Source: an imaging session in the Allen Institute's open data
# A shift of gaze that looks like learning in mouse visual cortex

After this mouse had watched one short sequence of moving stripes 1,248 times, neurons in its primary visual cortex (V1) answered those stripes 30 to 60 milliseconds sooner than before. A circuit that had learned to anticipate might do just that. But the same population answered stripes moving the opposite way later, by nearly the same amount. The mouse's eye had turned by about five degrees, and V1 was reporting faithfully when each stripe reached each spot on the retina.

That accident reveals which parts of the circuit are tied to exact position. V1 and the upper part of its neighbour, the lateromedial area (LM), followed the eye closely. The deeper cells of LM shifted half as much or less.

## The circuit and the experiment

From other work, signals from the eye reach V1 through the thalamus, arriving mainly in layer 4 and spreading to layers 2/3 and 5. LM is one of V1's main cortical targets and sends feedback to it. Each neuron watches a patch of the scene, its receptive field. "Simple" cells respond when light and dark edges fall in particular places within that patch. "Complex" cells respond to a suitably oriented edge almost anywhere in it. Predictive theories add that cortex learns what comes next and signals when it is wrong.

This session, from the Allen Institute's OpenScope project, followed 2,096 neurons for 74 minutes in one four-month-old male mouse: 1,148 in V1 and 948 in LM. Each area was imaged at about 60, 195, 315 and 400 µm deep, roughly from the top of layer 2 to layer 5. Excitatory and inhibitory neurons alike carried a fast calcium indicator concentrated in the cell body, and they cannot be told apart here. Activity is given as the percentage change in fluorescence, and differences between such values as points. The detector's dark signal shrinks these values, most in the dimmer top and bottom planes.

The head-fixed mouse had no task and shuffled slowly on a disc. For 28 minutes it saw gratings (fields of stripes) drifting in the directions 90°, 45°, 0° and 45°, followed by grey, each for 267 ms. On 140 repeats the third grating was replaced by a 90° grating, a 45° grating, grey or a flash, 35 times each. A test with 14 directions in random order came before the sequence and again after it. Later displays included a rapid random stream of gratings, gratings with irregular pauses, a continuously moving grating and small patches that mapped receptive fields. How familiar the gratings were from earlier days is unknown.

## V1 keeps time with the retina

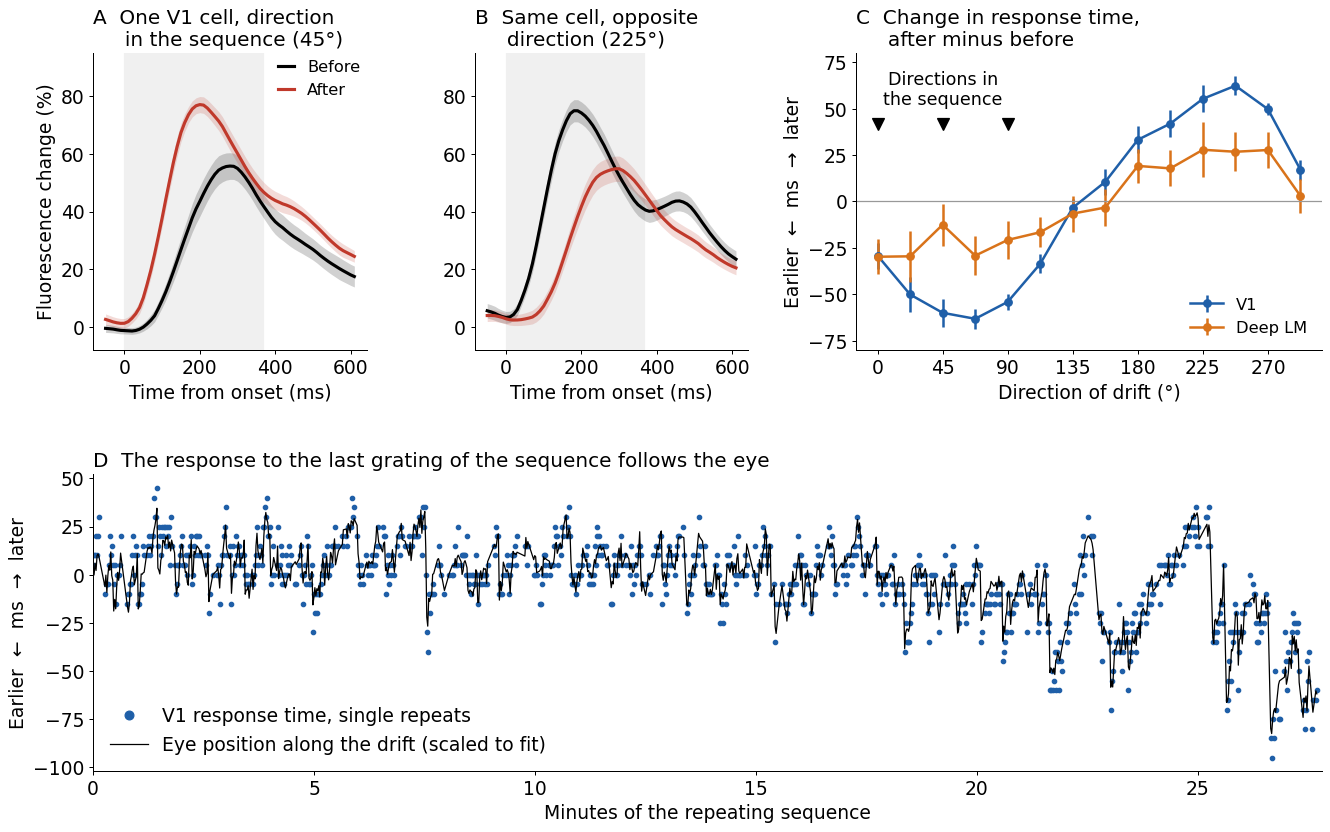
**1. The apparent anticipation is geometry.** The cell in panels A and B became quicker and stronger for the 45° grating it had seen so often, and slower and weaker for the reverse motion. Across 906 tuned V1 cells below the top plane, responses to the three directions of the sequence came 29, 60 and 54 ms earlier in the second test. Responses to their opposites came 33, 55 and 50 ms later (panel C). A direction absent from the sequence, 67.5°, gained most of all, at 63 ms.

Over all 14 directions the changes traced a cosine with an amplitude of 59 ms, which accounted for 99% of their variance. Shuffling trials between the two tests gave at most about 5 ms. The direction-independent speeding was only a few milliseconds.

A displaced eye produces exactly this pattern. Each grating started from the same position and drifted at 50 degrees per second. Moving a receptive field one degree upstream therefore brings each stripe to it 20 ms sooner. For the reverse motion the stripe arrives 20 ms later, and sliding the field along the stripes changes nothing. The neurons were advanced most for drift at 54°, and the eye camera independently showed a displacement along the axis at 48°. The turn was roughly five degrees, judged from how the cells locked to the continuously moving grating, and would shift a pure stripe-follower by about 95 ms. The population shifted less, probably because part of each response is tied to the grating's onset.

V1 also followed the eye from one repeat to the next (panel D). Over 988 undisturbed repeats, response time correlated with eye position at 0.92 to 0.94 for the last three gratings of the sequence, and at 0.77 for the first. For those three, the correlation stayed near 0.86 with slow trends removed, against at most 0.15 for mismatched records. The population's timing scattered only about 6 ms around the value predicted from behaviour. Responses advanced by 27 to 40 ms over the 28 minutes, but only 0 to 11 ms of that remained once gaze, pupil size and walking were allowed for.

The mouse walked less in the second test and its pupil was 18% larger in area, so a change of state may be why the eye moved. Yet arousal, bleaching or movement of the brain gives no obvious reason for opposite effects on opposite directions of drift. Within a single test, leftward and rightward eye positions produced their own cosine of about 30 ms. Fast and slow walking produced 5 ms.

The circuit did change with repetition, but early and in strength. Cells preferring 45° answered the last grating at 35% over the first five repeats and at 15% by repeats 50 to 100, and declined no further. That is the familiar course of adaptation. Cells preferring 90°, whose grating came once per repeat and after grey, slipped only from 18% to 15%.

## Depth changes what a cell cares about

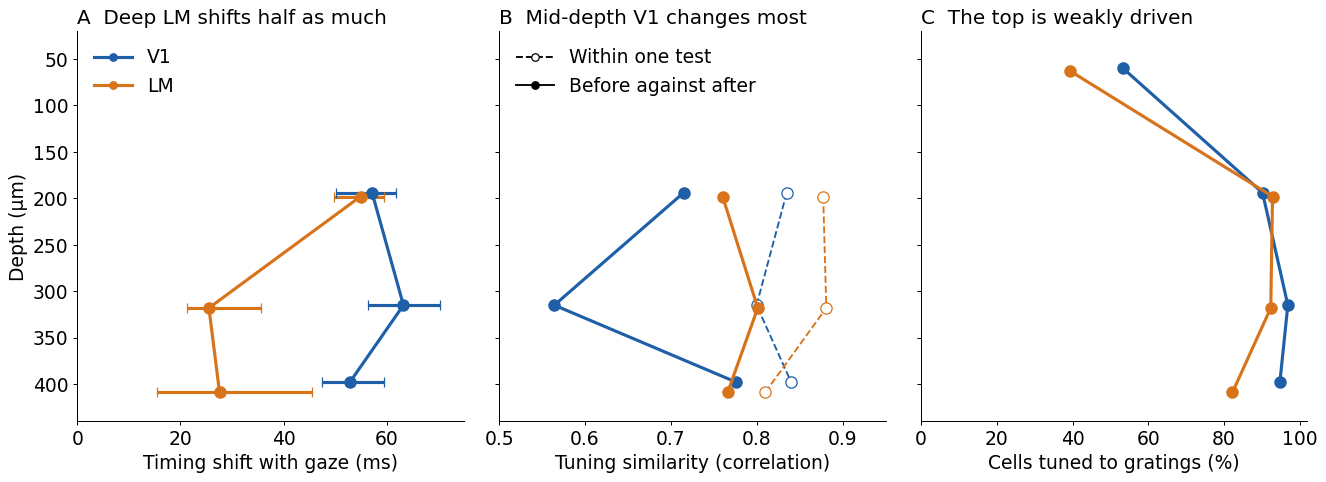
**2. Deep LM is less tied to stripe position.** The same turn of the eye shifted V1 responses by 57, 63 and 53 ms at the three lower depths (panel A, with 95% intervals). LM at 198 µm behaved like V1, shifting by 55 ms. At 318 and 409 µm, LM shifted by only 26 and 28 ms, and by about 10 ms on another measure of timing that left V1 near 55 ms. The sharpest step thus lay within LM, across 120 µm of depth. Cell bodies there widened from about 14 to 17 µm and became sparser, which suggests entry into layer 5. Poor signal is an unlikely explanation, since LM at 318 µm followed the sequence more reliably than any other plane.

Receptive fields grew at the same step. Where it could be mapped, the region in which a small patch could drive a cell was typically 15° to 22° wide in V1 and 19° in LM at 198 µm, but 33° and 31° in deep LM. One light and one dark stripe together spanned 25°. The probable mechanism is pooling: a cell that sums many inputs with scattered receptive fields finds some of them active wherever the stripes lie. Tolerance of such changes is known to grow along the lateral visual areas of rats (Tafazoli and colleagues, eLife, 2017).

The continuously moving grating supported the difference between areas better than the step within LM. Stripe position accounted for more than 2% of the moment-to-moment variance in 38% of V1 cells below the top plane. In LM the shares were 23%, 24% and 5% with increasing depth, so the 198 and 318 µm planes looked alike by this measure. Whatever activity did lock to the stripes in deep LM moved with the eye as far as in V1. Deep LM thus depends less on stripe position, but shows no sign of correcting for gaze.

**3. Preferences mostly hold, least well in the middle of V1.** Among 1,416 cells tuned in both tests, 82% kept their preferred orientation to within 22.5° across the 34 minutes between tests. Two halves of a single test agreed for 90%. Preferred direction was less secure, at 62% against 75%.

V1 at 315 µm, probably layer 4, changed most (panel B). The typical cell's tuning curve there correlated at 0.80 within a test but only 0.56 between tests. LM at the same depth, probably a different layer, fell from 0.88 to 0.80. Layer 4 is known to be rich in simple cells, and a brief grating can flatter or miss such a cell depending on where its stripes begin.

Gaze explains only part of this change. Across all planes, trials with more similar eye positions gave a similarity of 0.73 and those with less similar positions 0.66, both short of the 0.83 within a test. The cells most sensitive to gaze were not the least stable (correlation 0.04), and V1 at 398 µm shifted in time while keeping its tuning. The imaging planes drifted by less than 5 µm. Arousal, which contributes to apparent drift in other Allen recordings (Sadeh and Clopath, eLife, 2022), may account for more, and real plasticity is not excluded.

**4. Depth predicts responsiveness, while neighbours share little.** In the six lower planes, 92% of cells distinguished among the grating directions. At about 60 µm, only 53% of V1 cells and 39% of LM cells did (panel C). The gap in tuning persisted among cells that stood out equally well from their background. With the dark signal removed, the typical tuned cell in the top planes answered its best grating with 6 to 7 points, compared with 14 to 18 points at the two middle depths.

Both the share of responsive cells and their amplitude are known to roughly double from upper layer 2 to layer 4 (O'Herron and colleagues, eNeuro, 2020). The gradient here is similar. One guess is that these very shallow planes mix layer 1 interneurons with layer 2 cells that full-screen gratings suppress.

Within the lower planes, preferences were intermingled. Tuning curves correlated at 0.12 for cells less than 20 µm apart, 0.03 at 20 to 40 µm and 0.015 beyond 150 µm. Cells nearly above one another in adjacent planes reached only 0.04, so there was little sign of columns. Even the likeness of touching cells may partly be shared light. Trial-to-trial fluctuations spread further, correlating at 0.065 at 20 to 40 µm and still 0.05 beyond 150 µm, as expected from a widely shared input.

## When the sequence breaks

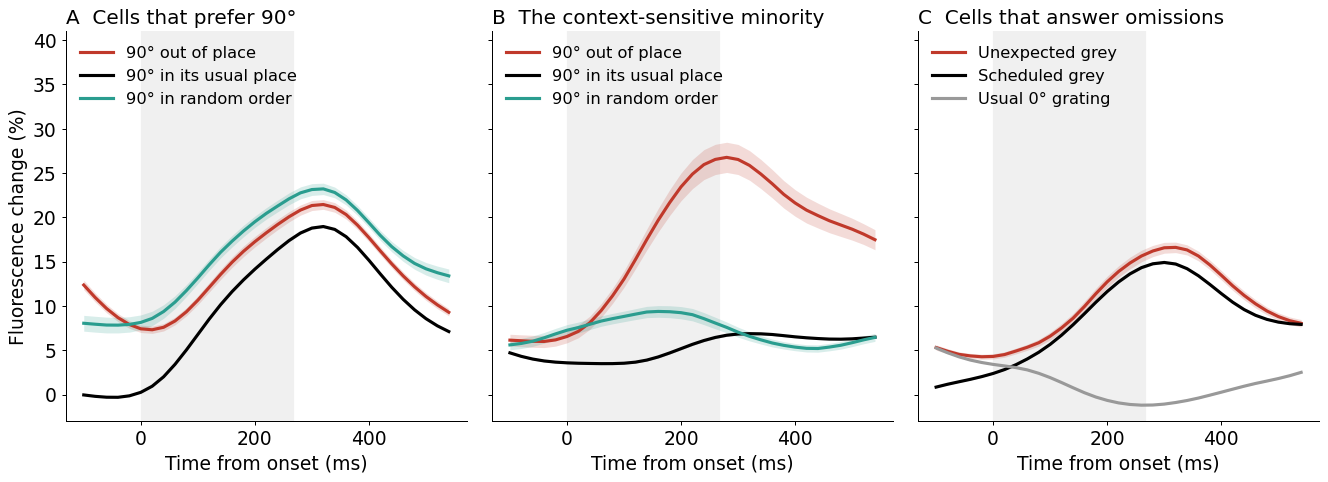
**5. Most cells do not flag the error, but a minority is sensitive to context.** The 248 cells that preferred 90° to the sequence's other directions in the separate tests gave no special answer when that grating appeared out of place (panel A; shading marks the stimulus). They averaged 19%, compared with 16% at its usual place, where they started from a lower level, and 21% in the random stream. The whole population likewise responded about equally to the misplaced and the random grating, at 5.8% and 5.6%, though only at 3.4% in the usual place after grey.

The average hides a minority. Some 123 cells, 6% of the total, responded more to the misplaced grating than to the same grating in its usual place, in the random stream or alone. The clearest of them, chosen on half the trials and measured on the rest, averaged 24%, against 6% at the usual place and 8% in the random stream (panel B). They responded little when grey or a 45° grating broke the sequence, and their answer did not grow as the repeats went on.

These look like detectors of one particular error, and unexpected gratings are known to raise response gain in V1 (Tang and colleagues, Nature Communications, 2023). The entirely predictable second 45° grating had such cells of its own, but only about a quarter to three-quarters as many, depending on how the response is measured. Some neurons evidently favour a stimulus only after a particular recent history, surprising or not. Uneven adaptation of their excitatory and inhibitory inputs could do this. Against so simple an account, the five chance transitions from 45° to 90° in the random stream drove the selected cells to only 6%. The previous grating alone seems not to be enough, and a contribution from expectation remains possible.

Omissions were easier to explain. Replacing the third grating with grey raised activity in 174 cells, but 94% of them also responded during the scheduled grey that ended every repeat. On held-out trials, omission cells averaged 14% for the unexpected grey and 12% for the scheduled one (panel C). Cells preferring the missing 0° grating stayed at baseline, so they did not fill it in. Multi-day training has been reported to produce omission responses (Knudstrup, Martinez and Gavornik, bioRxiv, 2024). In this session the cells mostly reported that the stripes had gone.

## Cells that prefer a screen without stripes

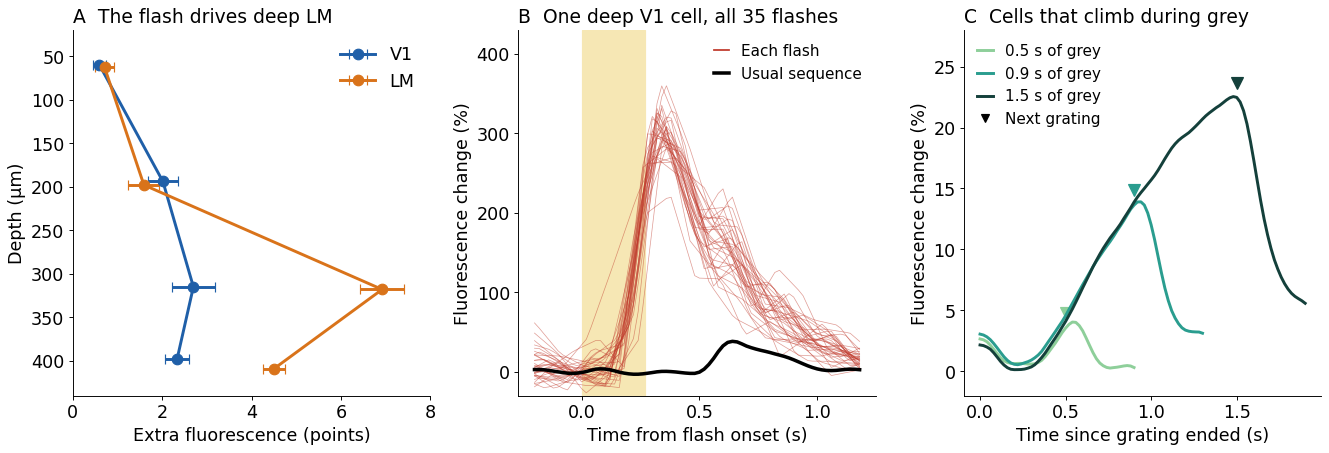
**6. A plain flash is the strongest interruption for deep LM.** The protocol calls one replacement a halt, but its settings describe a screen without stripes that swings in brightness. A faint pulse of stray light in the images and a 4% constriction of the pupil both indicate a flash. It raised population activity 2.6 points above the usual sequence, compared with 1.1 for the misplaced 90° grating, although at about 195 µm the two were similar. In LM at 318 µm the rise was 6.9 points (panel A). With the dark signal removed, both deep LM planes rose by about 8 points and the others by 2 to 4. The flash drove 32% of deep LM cells more than either the usual grating or grey did, compared with 12% in LM at 198 µm and 15% in V1 below the top plane.

The flash also revealed the session's most unusual cells. Twelve responded on every one of the 35 flashes, each time exceeding 99% of their ordinary trials, and ten of the twelve were in LM. One of the two in deep V1 peaked near 300% (panel B), although its best grating averaged only 18%. It reached half its peak at 240 ms, as the screen dimmed again. Several LM cells did so by 120 ms, while the screen was brightening. They may be driven by the retina's OFF and ON pathways respectively.

Flash cells showed no preference for a truly stationary grating, and their responses did not reliably fade from the first flash to the last. The large receptive fields of deep LM would suit a coarse change in brightness. Because the flash never appeared in a predictable setting, any part played by surprise cannot be separated out.

**7. One cell in nine climbs while the screen is grey.** During irregular pauses between gratings, 240 cells fell quiet, began to rise about a third of a second after the stripes vanished, and climbed to over 20% by 1.5 seconds (panel C). In the 11 pauses longer than two seconds they rose no further. The next grating removed about 70% of that activity within 0.3 seconds. These cells made up 10 to 23% of each plane from 194 to 398 µm, but only 4% of the deepest LM plane and 3 of the 355 top-plane cells.

The climb was five times larger in the cell bodies than in the surrounding tissue and was unrelated to pupil size or walking. It was already present, at about half its later size, in the test before the sequence. Similar ramps run uninterrupted through omitted images in electrical recordings from mouse visual cortex (Nitzan and Buzsáki, Science Advances, 2025).

Slow release from inhibition is a plausible cause. It may include a rebound, because the cells did not stay high during the mostly grey mapping display. Whatever the mechanism, their level carries the time since the last grating for about 1.5 seconds. A downstream circuit could read that as a short timer without these cells predicting anything.

## What one mouse can show

In this animal, two things that resemble prediction had plainer explanations. Earlier responses followed the eye, and omission responses also occurred for scheduled grey. The cells selective for a misplaced grating remain an open case, since an expected grating had such cells too, but fewer. None of this rules out learning over days. The layer assignments rest on depth and cell size alone, and each depth was sampled in one small field, so the step within LM needs confirming in other mice. The firmest result is how exactly V1 is bound to the retina: a few degrees of gaze, in a mouse whose head could not move, retimed hundreds of neurons by tens of milliseconds.

